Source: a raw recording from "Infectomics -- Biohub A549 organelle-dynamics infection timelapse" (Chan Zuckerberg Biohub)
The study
An archive of organelle dynamics during infection. Live A549 human lung adenocarcinoma cells carrying fluorescent reporters are filmed in 3D on Mantis, a combined label-free and light-sheet microscope. With this marker there are 45 dengue fields (five wells) and 9 uninfected fields (one well).

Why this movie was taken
It is one of the dengue fields (MOI 5), collected systematically and not selected for any event. Left panel: light-sheet fluorescence, green = TOMM20 (mitochondria), magenta = pAL40 (viral infection reporter). From general knowledge, not the record, flavivirus sensors of this kind are anchored in the endoplasmic reticulum and enter the nucleus once cut by the viral protease. Right panel: label-free phase of the same field, one plane. 67 frames, 30 min apart, 4 to 37 h after infection (taking the archive's 'hours post perturbation' as the first frame); 0.227 µm per pixel. Frame 23 is empty and shown black. Fluorescence is a projection that may not span the cells' depth, with fixed contrast and gamma 0.7; the brightest parts can saturate. Bleaching, drift and focus are uncorrected. Fields of one well can overlap.

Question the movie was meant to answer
Do the infection reporter, the mitochondria and cell shape change over this period after dengue virus is added and, if so, when and in which cells?

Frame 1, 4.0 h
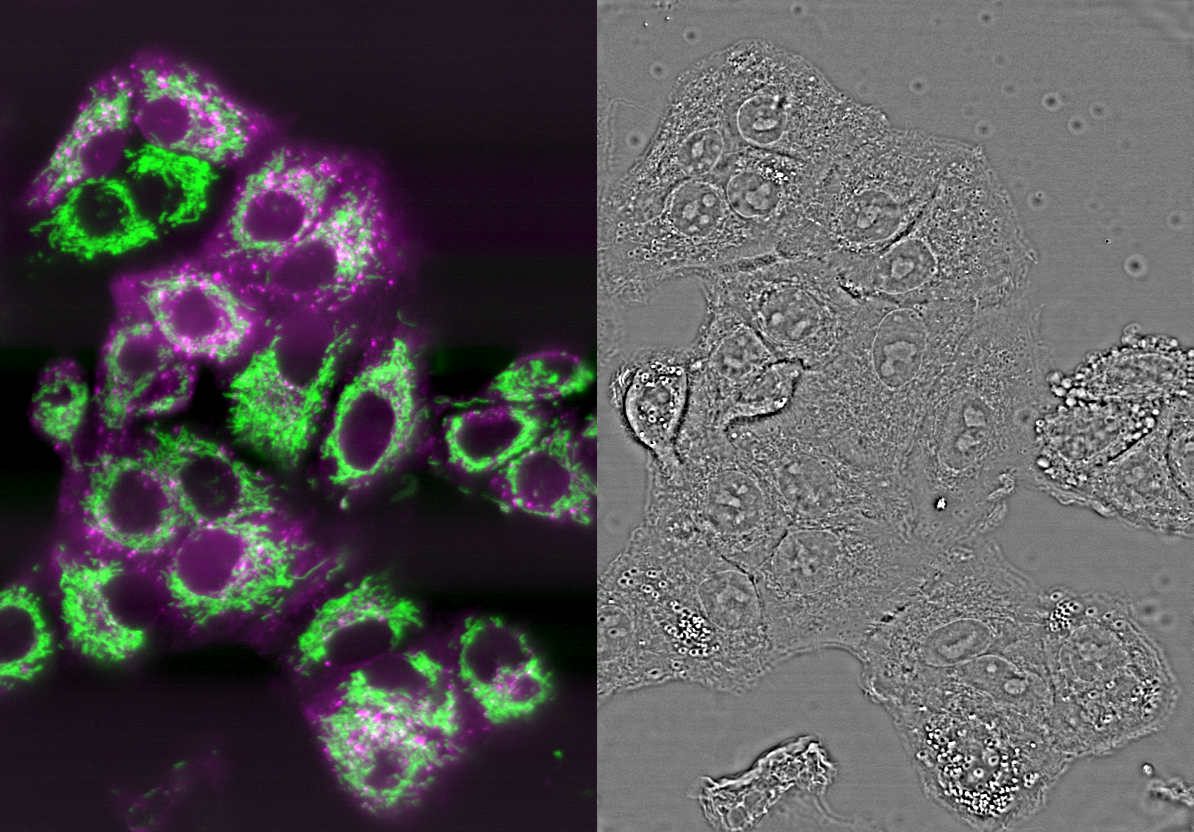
These A549 lung epithelial cells are probably still early in any dengue infection, with no clear wave of reporter activation yet. Dengue enters by endocytosis and translates its RNA on the endoplasmic reticulum, where its protease NS2B-NS3 is made and replication compartments form. If pAL40 works like similar sensors, it stays on that membrane until the protease cuts it and its fluorescent part moves into the nucleus. TOMM20, in the outer mitochondrial membrane, shows whether the organelles that supply ATP and host MAVS antiviral signalling change too; other work reports dengue both elongating mitochondria and cleaving mitofusins.

Now the mitochondria form mostly tubular networks around the nuclei, gathered to one side in several cells, as expected of living, spread cells. Reporter level varies widely: some cells carry diffuse signal and bright puncta, perhaps aggregates or lysosomes, while two neighbours near the top of the island have strong TOMM20 and almost none, so could not report infection. Several nuclei hold moderate reporter, but without a clear excess over the cytoplasm; this may be baseline leak or out-of-plane signal, so change within each cell matters most. Phase shows flat cells with intact nuclei and nucleoli, some rich in refractile droplets or vesicles, and a blebbed cluster apart from the island, stressed too early to blame confidently on virus.

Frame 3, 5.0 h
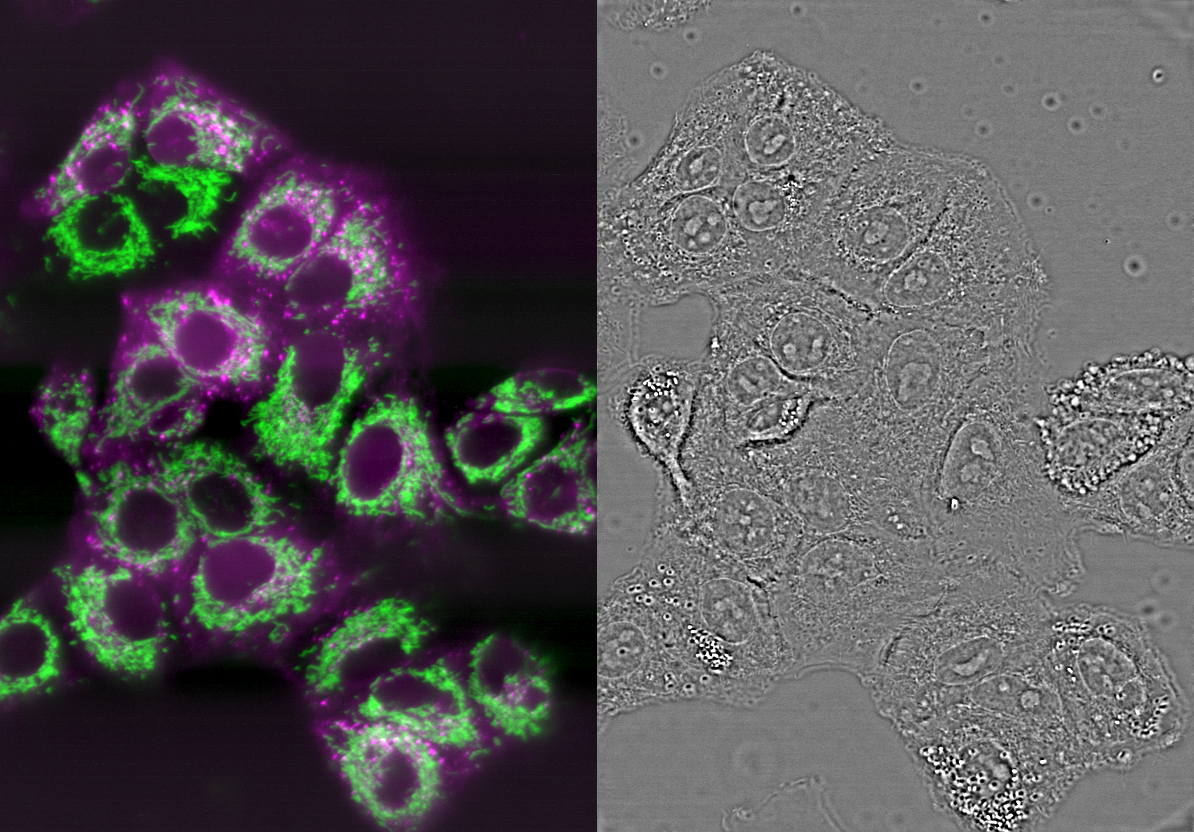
The infection machinery may already be working in one cell, though no cell shows a switch-like transfer of reporter from cytoplasm to nucleus. In the oval-nucleus cell at the right of the island, nuclear reporter rises at every frame and is nearly twice its 4 h level, while the central neighbour's nucleus stays flat and mitochondria cross neither nucleus. A drifting focal plane should have shifted both, so this small rise is probably real. It is early: a similar sensor in other cells began moving at about 8 h of dengue infection (PMC9640912), because incoming RNA must first be translated and replicated before much protease accumulates. The upper-middle nuclei do not change beyond noise, and the two reporter-poor neighbours remain so.

Mitochondria keep remodelling around the nuclei. In the oval-nucleus cell the network loosens and spreads outward, and here and in a few others the tubules look somewhat shorter. This could be ordinary fission, fusion and transport, mild imaging stress or focus, so it is not yet a viral effect. The island stays flat and attached with intact nuclei, and the separate cluster remains blebbed without visibly collapsing, which suggests stress rather than rapid death.

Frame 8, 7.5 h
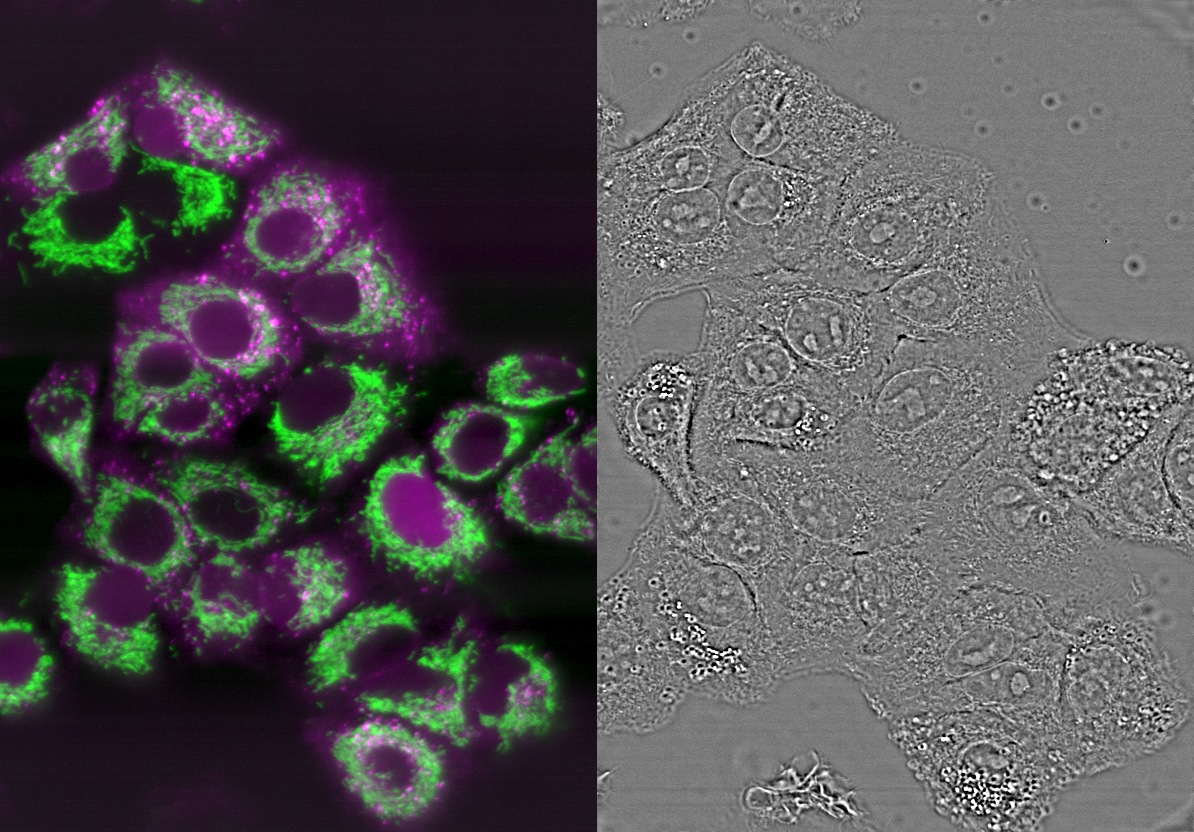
The oval-nucleus cell at the right of the island is now the first good candidate for reporter activation. Its nuclear reporter has climbed at every frame since 4 h, about fourfold by 7.5 h, while the signal among its mitochondria falls by roughly a quarter, so reporter seems to be moving rather than simply accumulating. Its central neighbour and the upper-middle nuclei show no comparable rise, which argues against focus. If pAL40 works as assumed, enough NS2B-NS3 has probably built up on this cell's endoplasmic reticulum to cut it. The mitochondria stay a dense perinuclear network, without collapse or clear fragmentation.

In the lower middle, a flat cell rounds up and separates its chromosomes by 6 h, and its two daughters have respread by 7 h, sharing mitochondria and reporter. Division therefore continues in the dengue-exposed island, though this cell's infection status is unknown. Mitosis opens the nucleus, so reporter in these daughters needs cautious reading. The reporter-poor pair remains uninformative, and the blebbed cluster persists.

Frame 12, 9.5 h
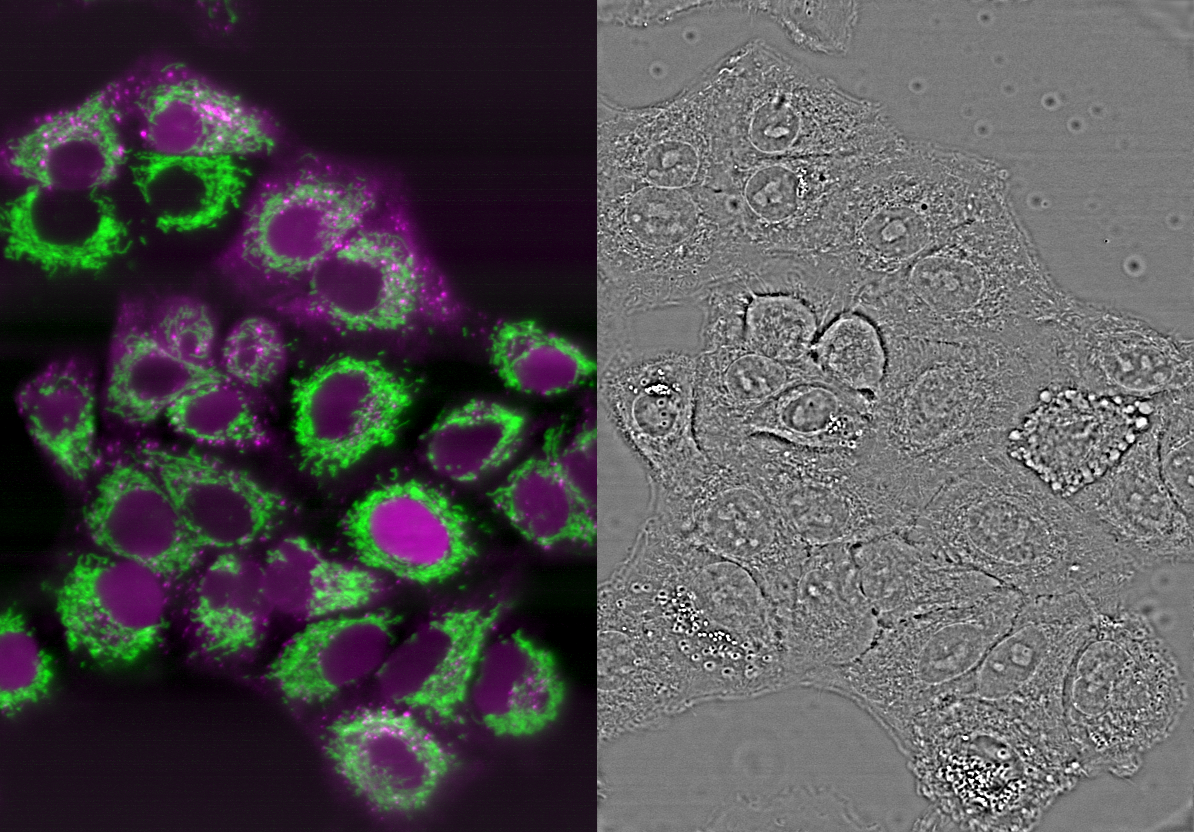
The oval-nucleus cell goes on moving reporter into its nucleus, so activation there looks sustained rather than transient. If the sensor works as assumed, its protease keeps cutting it while nuclear signal accumulates. The likely second responder is the cell at the upper right edge, whose nucleus fills by 9.5 h as its cytoplasm stays dim. This is the upper cell of the blebbed cluster: it smooths and flattens from 8 h with an intact nucleus and a tubular TOMM20 network, so its early blebbing was reversible stress and did not prevent activation. Smaller nuclear rises in several lower cells could still reflect a shifted plane.

The oval-nucleus cell's mitochondria close into a compact ring, but the central neighbour does the same without comparable nuclear reporter, so this need not be viral.

In the upper middle, a flat cell rounds up by 9 h and splits into two still-rounded daughters by 9.5 h. Both receive mitochondria and reporter puncta, so division continues in the exposed island.

The lower cell of the cluster stays compact and blebbed but keeps its own TOMM20 network, arguing against collapse of the whole cluster.

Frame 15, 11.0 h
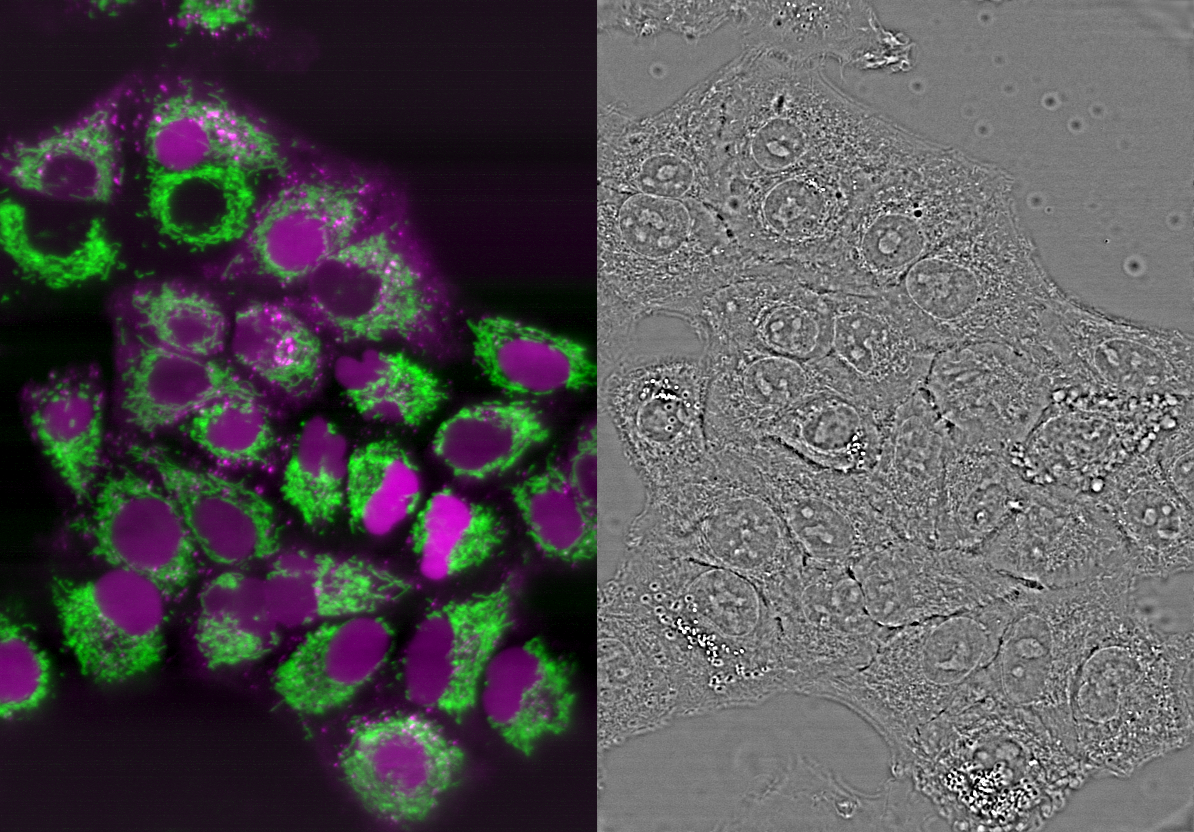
The oval-nucleus cell and its central neighbour both divide, so early reporter activation has not stopped this cell's cycle. Both round up with chromosomes aligned by 10 h, split by 10.5 h and flatten by 11 h. Their compact mitochondrial rings at 9.5 h now look like preparation for mitosis rather than a viral effect.

The oval-nucleus cell loses its strong nuclear signal as it rounds, probably because the reporter disperses when the nuclear envelope opens. Both its daughters then concentrate it in lobed, re-forming nuclei, well above those of the neighbour's daughters. This suggests they inherited a soluble, import-competent pool, as a cleaved sensor would provide, though it does not prove infection. All four daughters inherit dense TOMM20 networks, gathered beside the nucleus.

The upper-right edge cell's nucleus keeps brightening, strengthening it as second candidate, and two upper nuclei rise while adjacent ones stay dim, which disfavours a simple focus change. The blebbed cell spreads and shows its nucleus, so it may be recovering.

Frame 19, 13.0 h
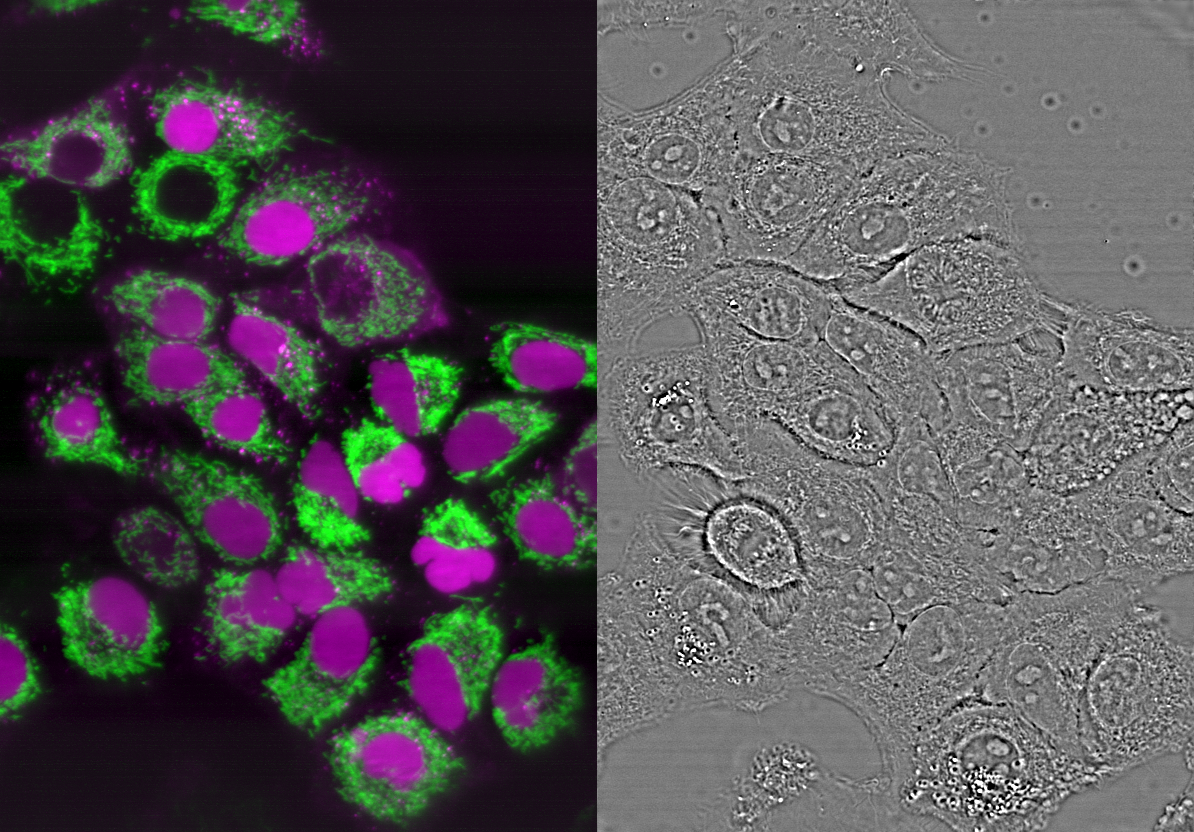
Reporter activation is spreading beyond the first lineage. The two upper nuclei flagged at 11 h brighten steadily, each by more than 70%, and as their puncta and cytoplasmic haze fade, reporter seems to be moving inward, as protease cutting would predict. The upper-right edge nucleus also keeps climbing, by about half since 11 h, which strengthens it as the second responder. Nuclei in the central-left group and the lower-middle sisters start from lower levels but roughly double or more. In uninfected wells filmed the same way, reporter stays with the perinuclear cytoplasm over these hours, so bleaching, focus or imaging stress alone is a poor explanation.

The oval-nucleus cell's daughters hold strong nuclear reporter, so that pool outlasts nuclear reassembly. Their nuclei stay lobed while the neighbour's daughters' become smoother; the cause is unclear.

Two more cells probably enter mitosis by 13 h. The upper dim-nucleus cell shows thread-like chromatin and contracted edges. A lower-left cell rounds abruptly after 12.5 h, leaving retraction fibres and losing its nuclear reporter; its weaker TOMM20 probably reflects mitochondria lifting out of the sampled depth. Other networks remain intact, without general fragmentation.

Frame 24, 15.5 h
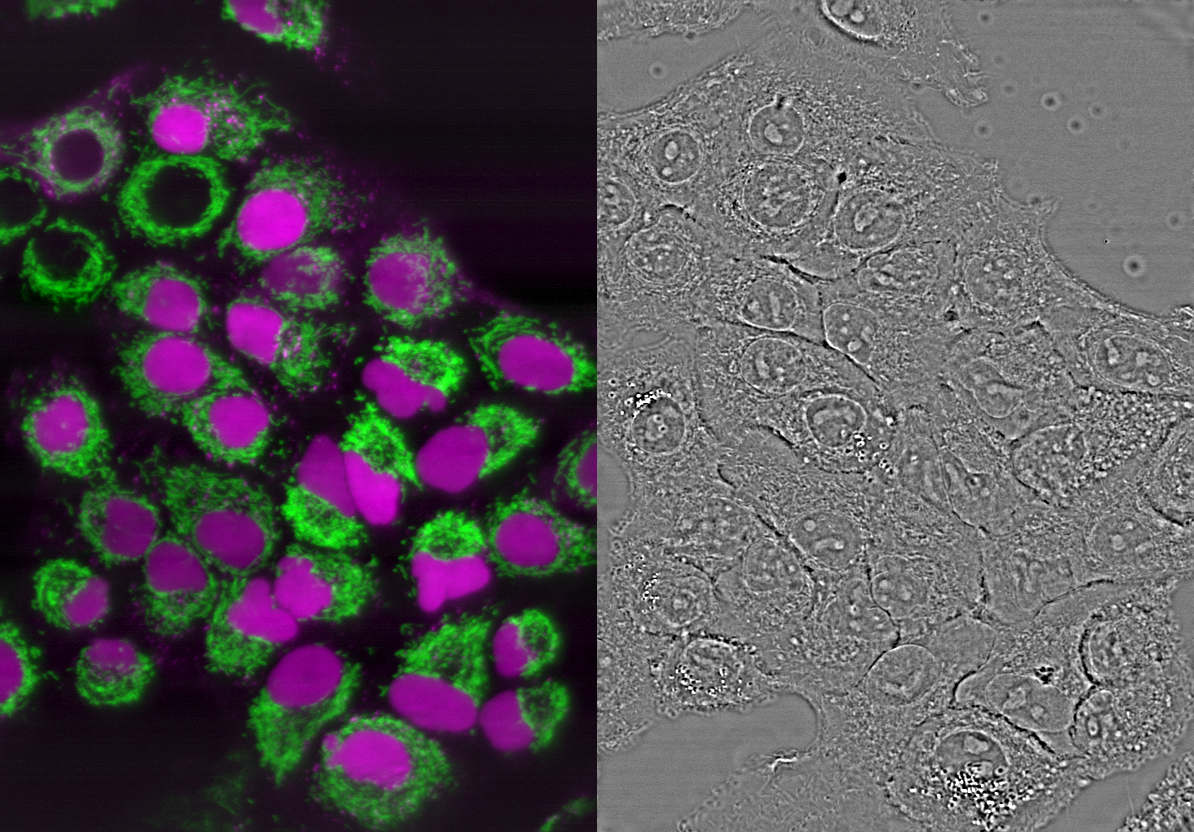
Nuclear reporter now builds up in several cells that have not just divided, which strengthens the case for spreading activation. In the central-left trio the nuclei keep brightening while cytoplasmic puncta thin out, and the lower-middle sisters born around 6 h also rise. Their nuclei closed hours ago, so mitotic mixing alone is a poor explanation; protease cutting fits, though unproven. The upper-left cell still keeps its nucleus darker than its cytoplasm, suggesting little or no cutting there.

Division remains brisk. Both mitoses suspected at 13 h produce daughters, and a lower-right cell, the lower-left droplet-rich cell and one reporter-poor cell also divide. The upper mother's dim nucleus gives rise to daughters with moderate nuclear signal, which could be cleavage or trapping at envelope reassembly. The reporter-poor daughters stay dark.

Lobed nuclei now also appear in the central neighbour's lineage, while one oval-nucleus daughter smooths, so lobing does not mark activation. Mitochondria stay networked, often capping indented nuclei.

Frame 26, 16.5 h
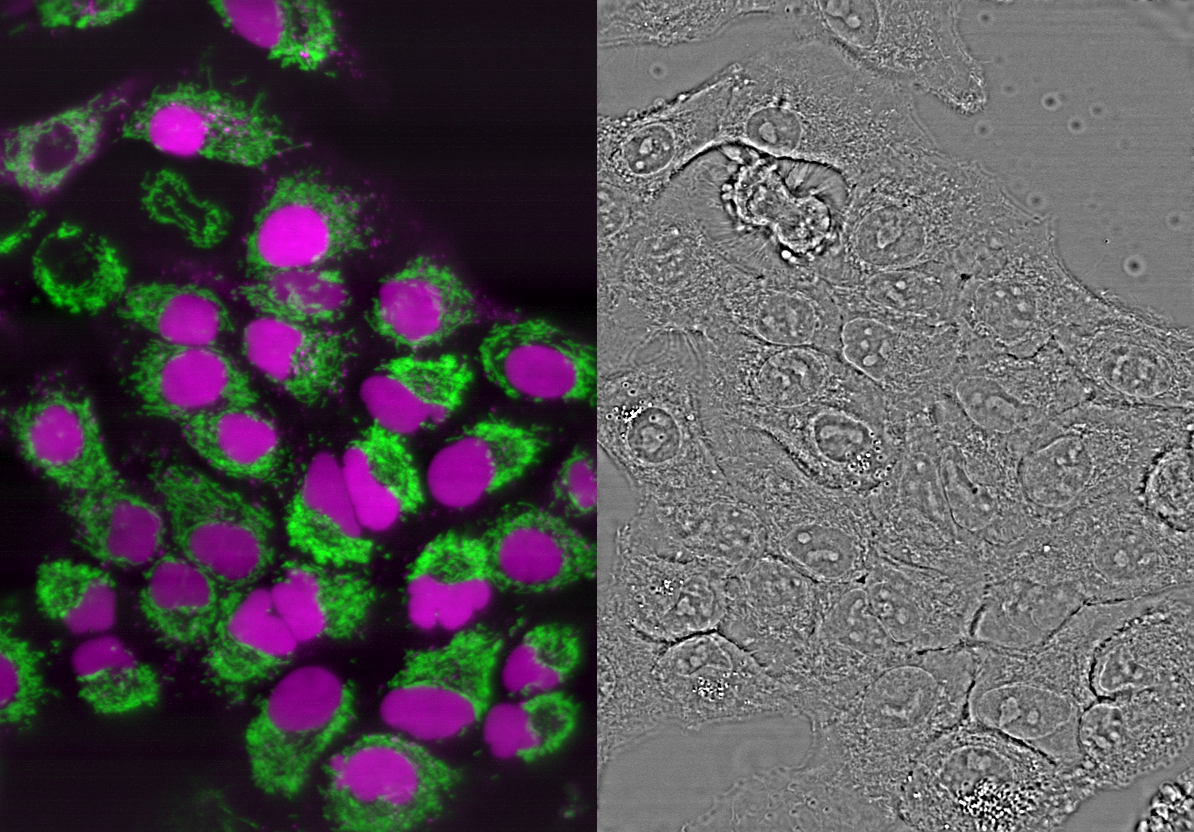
A reporter-poor cell in the upper left is now probably dividing. Its chromatin turns granular by 16 h, like prophase, and by 16.5 h it has rounded into an hourglass tethered by retraction fibres, with TOMM20 mitochondria lining the pinched outline. Its surface blebs heavily, which can happen in cytokinesis when myosin contracts the cortex, so respreading daughters would rule out death. Its neighbours bend around it and the reporter-excluding upper-left cell narrows, probably because the rounding cell pulls on shared contacts.

A right-edge cell also rounds by 16 h as its nuclear reporter disperses, then shows a small bright nucleus at 16.5 h, consistent with mitosis and re-import.

Activation now advances in one lineage. The two daughters of the upper dim-nucleus cell each gain a tenth or more in nuclear reporter within this hour, while the already bright upper-middle and central-left nuclei change by only a few percent. Their nuclei closed about two hours ago, so trapping at envelope reassembly no longer explains the rise; a later start of protease cutting fits better. Mitochondria remain networked in reporter-rich and reporter-poor cells alike, though the latter may also be infected and simply unable to show it.

